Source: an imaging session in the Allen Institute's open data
# Interneurons of visual cortex signal the changes a mouse fails to report

Judged by the water it earned, this mouse hardly noticed when a picture changed. It was rewarded on 9% of changes. Its legs and its visual cortex say otherwise. About a tenth of a second after a new picture appeared, the inhibitory network of primary visual cortex was responding twice as strongly as it did to a repeat. A moment later the running mouse braked. The lick, if it came at all, usually came too late.

The session therefore separates detecting a change from acting on it in time. It also shows that inhibitory cells carry far more than a common alarm. Nine in ten distinguished between the pictures, and together they gave each picture its own lasting pattern.

## The circuit and the experiment

Inhibitory interneurons control when and how strongly the excitatory cells of cortex fire. In the usual scheme, parvalbumin cells inhibit cell bodies, somatostatin cells inhibit dendrites, VIP cells mainly inhibit other interneurons, and neurogliaform cells spread slow inhibition through the upper layers. In this seven-month-old male, the calcium indicator jGCaMP8s was targeted to all inhibitory classes together. Any class name attached to a group of cells below is a guess.

The recording covers 719 cell bodies at seven depths, from 95 to 396 µm, in a column 400 µm wide. Each depth was sampled about 9.5 times a second for an hour. An eighth plane, at 44 µm, was too dim to count. Between the cell bodies lies the neuropil, here a mesh of inhibitory axons and dendrites, which gives a pooled view of the network. A cell's brightness means its fluorescence above that surrounding glow.

The mouse, still in training, was head-fixed and free to run on a disc. One of eight natural pictures appeared for a quarter of a second, followed by half a second of grey. It repeated, typically 13 times, before another took over. The same eight kept returning, so a "new" picture here is different from the last, not unfamiliar. A lick 0.15 to 0.75 s after the change earned water, and premature licks postponed the change. There were 4,803 flashes and 276 changes, the first five of them rewarded for free.

## 1. The change signal arrives whether or not the mouse licks

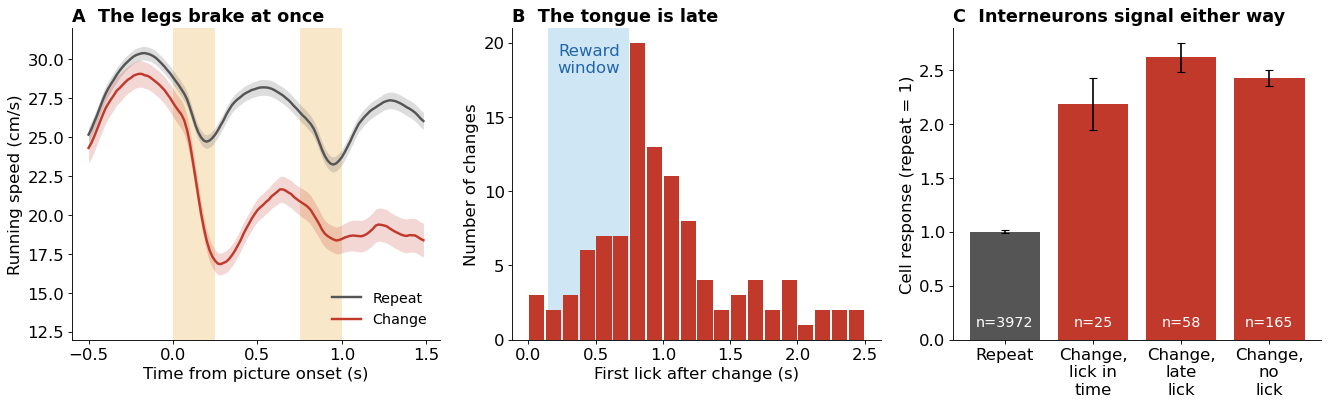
The mouse earned water on 25 of 271 changes, and guessing alone would have earned about 16. On another 58 its first lick came 0.75 to 1.5 s after the change, just past the deadline (panel B). These late licks were not random. The chance of starting to lick in that interval was 24%, against 8% at comparable moments when the picture did not change.

The legs were much quicker (panel A; orange bands mark the pictures). When the mouse was running, a change cut its speed by 11 cm/s, from about 28 to 17, whereas a repeat cut it by 4. The two curves parted after about 0.12 s. Braking was just as strong on changes that drew no lick at all.

The interneurons marked all these changes much alike (panel C). Cells driven by the pictures responded 2.4 times as strongly to a change as to an average repeat. The factor was 2.2 before a timely lick, 2.6 before a late one and 2.4 when no lick followed. Braking did not produce this signal. The response was still 2.2 times the repeat level on the 26 occasions when the running mouse failed to slow. Larger responses did go with harder braking (correlation 0.3), but mainly because both grew with running speed. At a given speed the correlation was only 0.1.

The link to licking was also weak. For the same picture and speed, responses were about 11% larger when a lick followed within 1.5 s. Allowing for the time in the session and the mouse's recent licking left 7%, which could be chance. The rewarded changes on their own showed no advantage.

Most failures therefore probably arose beyond this circuit, in motivation or in turning detection into a prompt lick. The braking could be an orienting reflex or a learned preparation to drink. It persisted through the last minutes, when licking had almost ceased, which favours a reflex. It need not pass through visual cortex at all.

## 2. One showing halves the response, and a trace outlasts many seconds

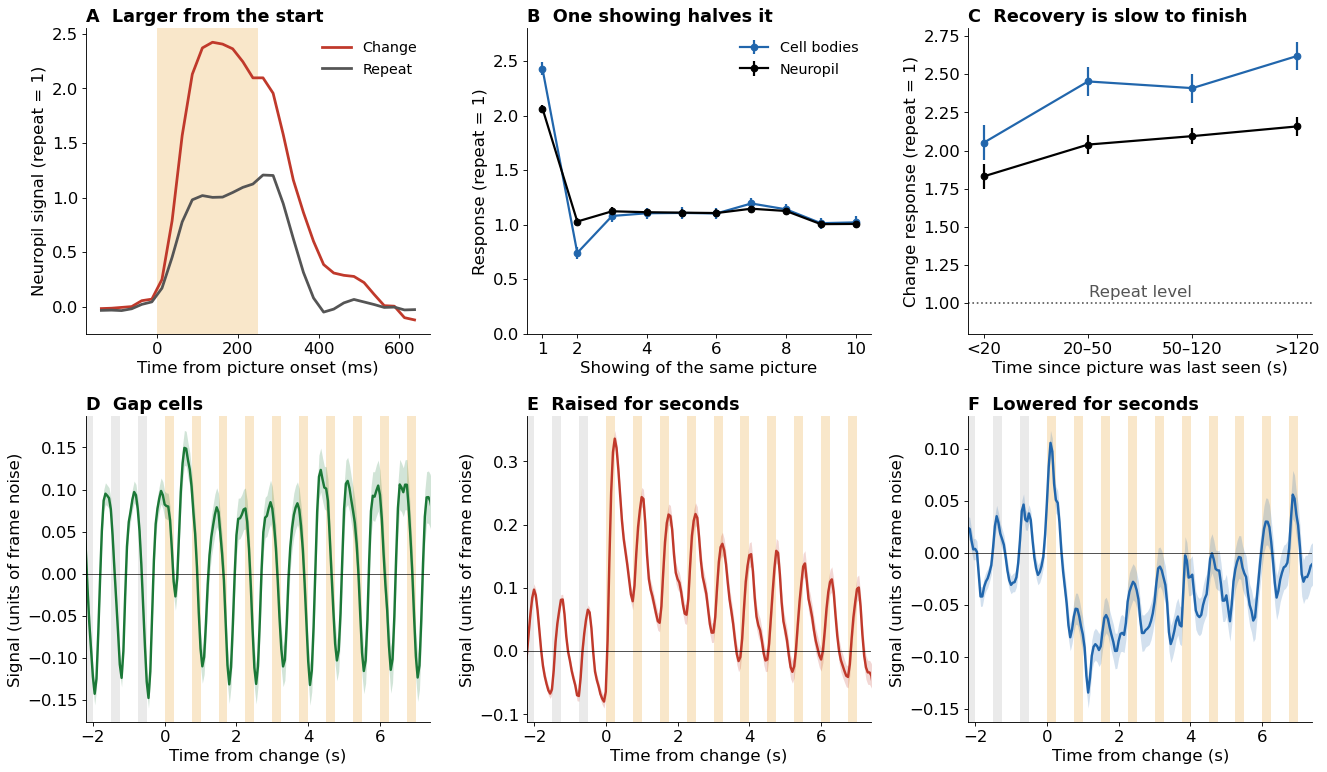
The neuropil's response to a new picture was larger almost from its start, and was already double the repeat response about 50 ms after it began to rise (panel A). Overall it was 2.1 times as large, with nearly the same factor at every depth. The same physical picture gave both responses, so stray light from the screen cannot explain the difference. Among cell bodies, 34% responded significantly more to changes, and only five cells responded less.

Nearly all the adaptation happened in one step (panel B). By the second showing the neuropil response had halved, and it changed little over the next eight. The dip in cell bodies at the second showing probably reflects calcium still falling from the first. The length of the preceding run, from 10 to 80 flashes, made no detectable difference to the change response. The network showed no growing surprise.

Recovery had a slow part (panel C). When a picture returned after less than 20 s, the cells responded 22% less than when it had been away for over two minutes. The neuropil responded 15% less. This held after allowing for running and for which two pictures were involved (p ≈ 0.004 in cell bodies). In the neuropil it came mainly from the first half hour. Neither braking nor licking showed a matching effect.

An early difference that appears after one showing fits depression of the synapses carrying that picture into and through cortex. A new picture would then arrive over rested synapses. Hu and colleagues (2021) showed that a model of this kind can solve the task and resembles cortical activity. Their synapses recovered with a time constant of 1.5 s, however, and would be fully rested after the typical 14 s absence of these quickly returning pictures. A second, slower form of picture-specific adaptation seems to be present here.

Over the hour there was no comparable fatigue. During running, the change response in the four quarters of the session was 2.4, 2.6, 2.4 and 2.7 times the average repeat.

## 3. Minorities of cells move against the crowd

A repeated picture brightened 61% of cells, typically by about 6%. Another 59 cells, or 8%, did the reverse, although both shares depend heavily on how much surrounding glow is removed. These gap cells dimmed during the picture and recovered in the grey (panel D above). Nearly all of them, 56, dimmed for at least six of the eight pictures. They were almost absent at 95 µm, with one among 126 cells, commonest at 244 µm, with 14 among 82, and rare again at 303 µm.

The mouse's speed also rose and fell with every flash, so gap cells might simply have been following the legs. But 80% of them still dipped when the mouse stood still, though the average dip was at most half as deep. At a change their dip shrank by about half.

VIP cells are known to be suppressed by familiar pictures in this task and driven by unfamiliar ones (Garrett and colleagues, 2020). Cells of the Sncg class are also suppressed by visual stimuli (Bugeon and colleagues, 2022). Either could supply the gap cells.

A change also divided the population for several seconds. Over the next three flashes, 84 cells stayed above their earlier level and 40 fell below it, beyond what running, licking or picture preference explained (panels E and F). Cells picked out on half the changes kept their direction on the other half almost nine times in ten. The lowered group brightened briefly, sank to a trough at about one second, and recovered over about five seconds.

The balance depended on depth. At 95 µm, lowered cells outnumbered raised ones by 12 to 3. Deeper down, raised cells led by 81 to 28, but that lead came from 152 to 303 µm. At the two greatest depths the groups were about even. The raised group may partly reflect lingering calcium, but lingering calcium would not push a cell below its starting level. One guess is that interneurons recruited by the change suppress a set of other interneurons, many of them superficial.

## 4. Each picture sets its own pattern of inhibitory activity

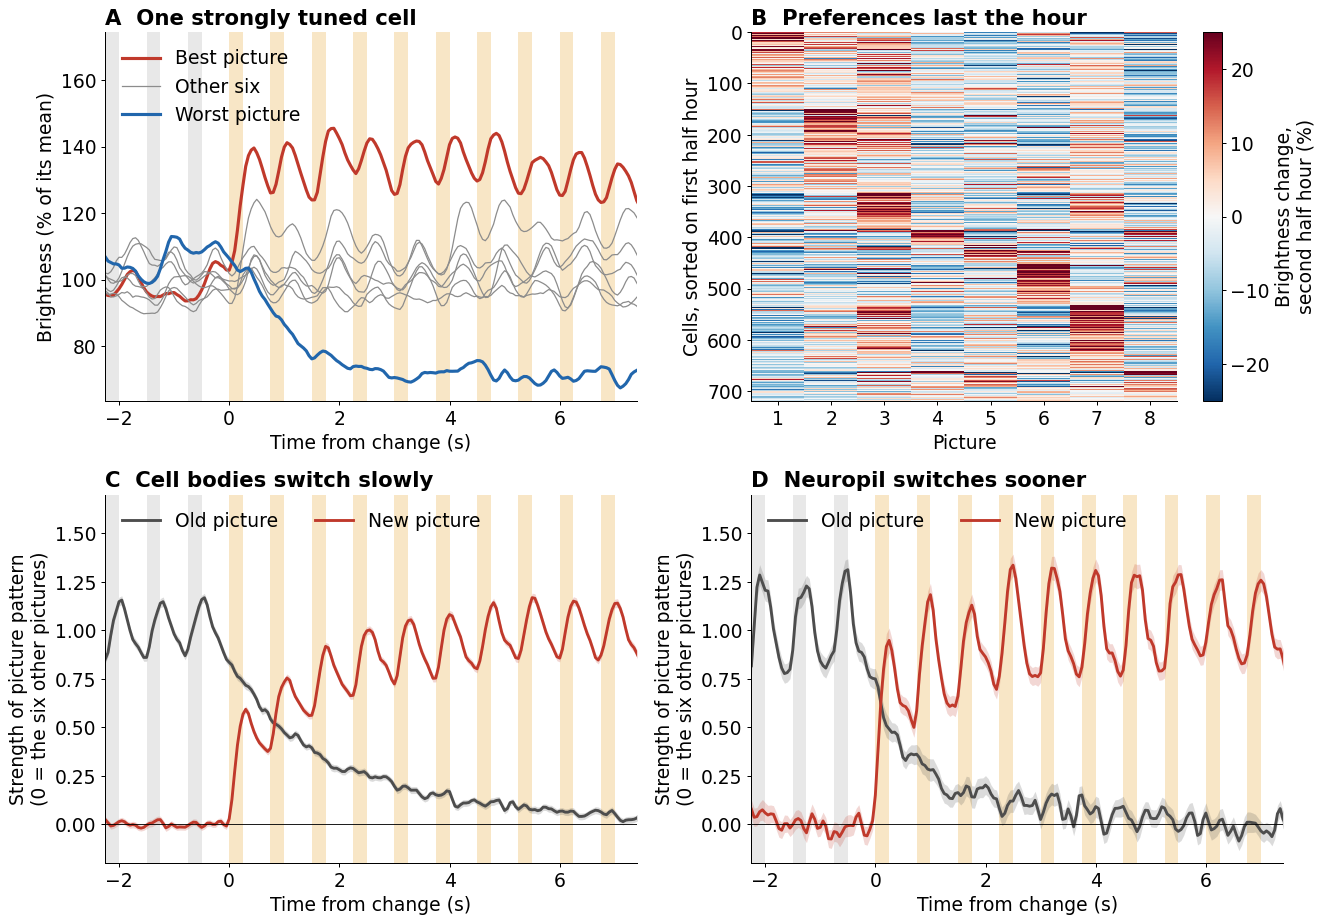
The flash-by-flash response understates what these cells register. As a picture repeated, each cell settled at a level of brightness that depended on the picture (panel A shows an unusually strong case). This was true of 91% of cells, and of at least 81% at every depth. Allowing for running and licking left the fraction unchanged. When the picture sequence was shifted out of register with the activity, essentially no cells passed.

Most preferences were modest. With a cell's best and worst pictures chosen in one half hour, their difference in the other half hour was a median 19% of its brightness. The middle half of cells lay between 11% and 31%. Preferences were stable, with a median correlation of 0.73 between the two half hours (panel B). Every picture was the favourite of some cells, from 5% to 22% of the tuned population.

Because cells disagreed, the population's average level differed by only about 8% across pictures. The pattern, however, was unmistakable. From the fourth showing onward, a single flash cycle identified the picture 98% of the time in held-out parts of the session, where chance is 12.5%. Once the shared local glow was removed, neighbours were no more alike than distant cells. Their preferences correlated at about 0.1 whether they lay under 30 µm or over 250 µm apart.

Changing the picture thus mostly redistributes inhibitory activity among cells. A likely basis is that each interneuron draws on its own weighted set of excitatory partners. Parvalbumin cells are known to inhibit most strongly those pyramidal cells that excite them strongly and respond like them (Znamenskiy and colleagues, 2024). If that wiring applies here, each picture receives inhibition fitted to the cells it activates.

## 5. Cell bodies hold the old picture longer than the neuropil does

The pattern survived the grey gaps. Late in a gap, cell bodies still identified the picture 94% of the time. It even survived a change. During the first cycle of a new picture, the cell bodies still indicated the old picture on 84% of occasions. The old pattern faded with a time constant of 2.3 s, and the new one overtook it only at the second flash, nearly a second later (panel C above).

This looks like the short-term memory the task requires, but three observations argue for caution. The old pattern decayed smoothly, without any visible disturbance from the new flashes. The new pattern climbed in steps, one per flash, as in a leaky store being filled. And the neuropil switched sooner (panel D). There the new pattern led within about 0.15 s. In the second flash cycle about a quarter of the old pattern remained, against half in cell bodies.

The simplest explanation is that cell bodies accumulate calcium and clear it slowly, while thin processes follow firing more closely, although the two signals may also favour different cell classes. The cells did receive the new picture promptly. Their rise in brightness at its first flash identified it 54% of the time, well above chance.

Even the neuropil identified the picture about half the time late in the grey. But it has a slow tail of its own, perhaps from out-of-focus cell bodies, so this does not show that firing bridges the gap. Only recordings of spikes could settle that. What the session establishes is that the calcium in an interneuron's cell body reports the last few seconds of vision, and can point to the wrong picture just when the picture changes.

## 6. Inhibitory activity rises with running and falls with drinking

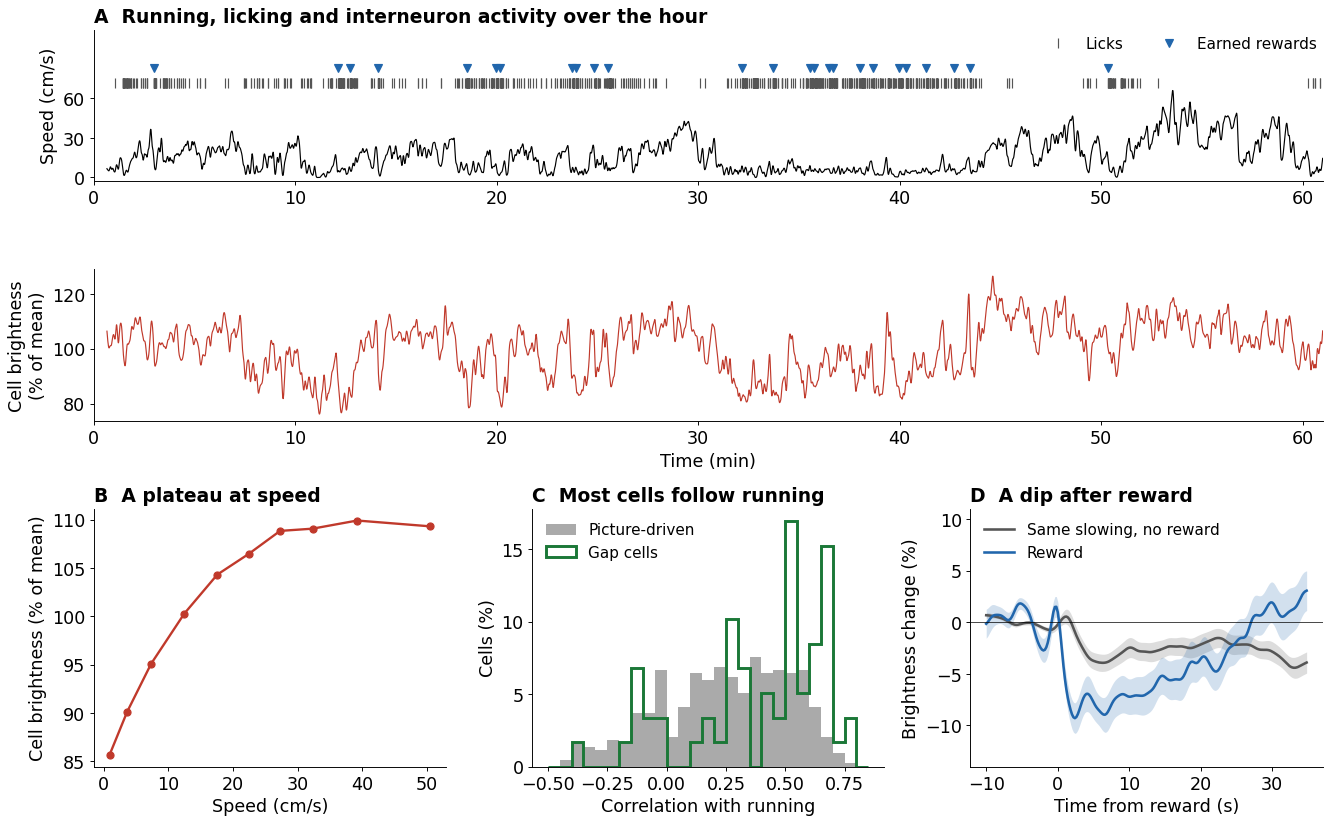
The mouse alternated between fast running and slower spells of licking (panel A). Below 10 cm/s it began about 11 lick bouts a minute, and above 25 cm/s only 0.3. After minute 45 it mostly ran, and earned one reward in 84 changes.

The interneurons followed these spells closely. Activity rose with speed in 66% of cells and fell in 10%. Mean brightness was 27% higher at about 30 cm/s than at rest, and levelled off at higher speeds (panel B). The neuropil rose too, so cell bodies shifting in and out of focus are an unlikely cause. Gap cells followed running more closely than picture-driven cells, with median correlations of 0.50 and 0.27 (panel C). Part of that difference came from their being brighter.

Compared with rest, running strengthened responses to repeats much more than responses to changes. In cell bodies the repeat response grew by about 80% and the change response by about 15%. In the neuropil the figures were about 35% and zero. A change therefore stood out more when the mouse was still, at 3.4 times a repeat in cell bodies, than when it ran, at 2.1 times. This comparison rests on only 43 changes at rest, after which the mouse often began moving. Above 10 cm/s, both responses grew together with speed and their ratio stayed near two.

After a reward the network moved the other way. From 2 to 15 s after an earned drop, mean brightness was down by 7.4%. Unrewarded moments with the same slowing gave 3.0% (p = 0.002). Recovery took about 25 s (panel D). In all, 236 cells dimmed and 11 brightened, and the cells most excited by running dimmed most reliably.

Locomotion is known to activate VIP, somatostatin and parvalbumin cells together during visual stimulation (Pakan and colleagues, 2016). Differences between subtypes track their acetylcholine receptors (Bugeon and colleagues, 2022). Running and drinking may move a single arousal-related drive in opposite directions, although the effect of water cannot be separated from that of sustained licking. In this mouse, a highly active inhibitory network marked the periods of least work on the task.

## 7. Few cells are silent, and few are sparse

Nearly a third of the cells, 225, had no detectable rise or fall with the average repeated flash. Yet 83% of those had a picture preference in their sustained level. Only 38 cells, or 5%, showed no visual effect of any kind. They were about a quarter as bright as the rest relative to noise, so true indifference to the screen may be rarer still.

Most cells fluctuated continuously around a working level. During the task only 27, or 4%, had activity strongly skewed towards occasional large events. Even among the best-resolved quarter of cells the share was just 6%. Of the 27, 24 lay at 244 µm or shallower, but so did 78% of the best-resolved cells. Each had a median of 15 large episodes in the hour, lasting about 7 s at half height. Running took up 59% of the time but held 81% of the episodes.

Episodes that long probably represent many spikes. The picture overall fits cells that fire continuously and signal by adjusting their rate, with a small group that switches on for seconds at a time, perhaps at peaks of arousal.

## How far this reaches

This is one hour in one mouse. It cannot say whether the late licking was a stage of learning or a poorly motivated day. No pupil measurement was available, so arousal is inferred from behaviour, and eye movements are uncontrolled. The neuropil starts rising implausibly close to picture onset, so neural times may read a few tens of milliseconds early.

Single cells were dim against a strongly responsive neuropil. As more or less background is removed, the share driven by the average flash ranges from 27% to 91%, the share preferring changes from 18% to 74%, and the number of gap cells from 215 to 16. Picture preference is much firmer, staying between 90% and 94%. Some cells probably appear at two depths, but dropping every candidate moved the main fractions by no more than two percentage points. Focus drifted by less than 3 µm.

The firmest result is the contrast between circuit and behaviour. All hour, these interneurons registered which picture was showing and whether it had just changed, while the mouse turned that information into water on fewer than one change in ten.

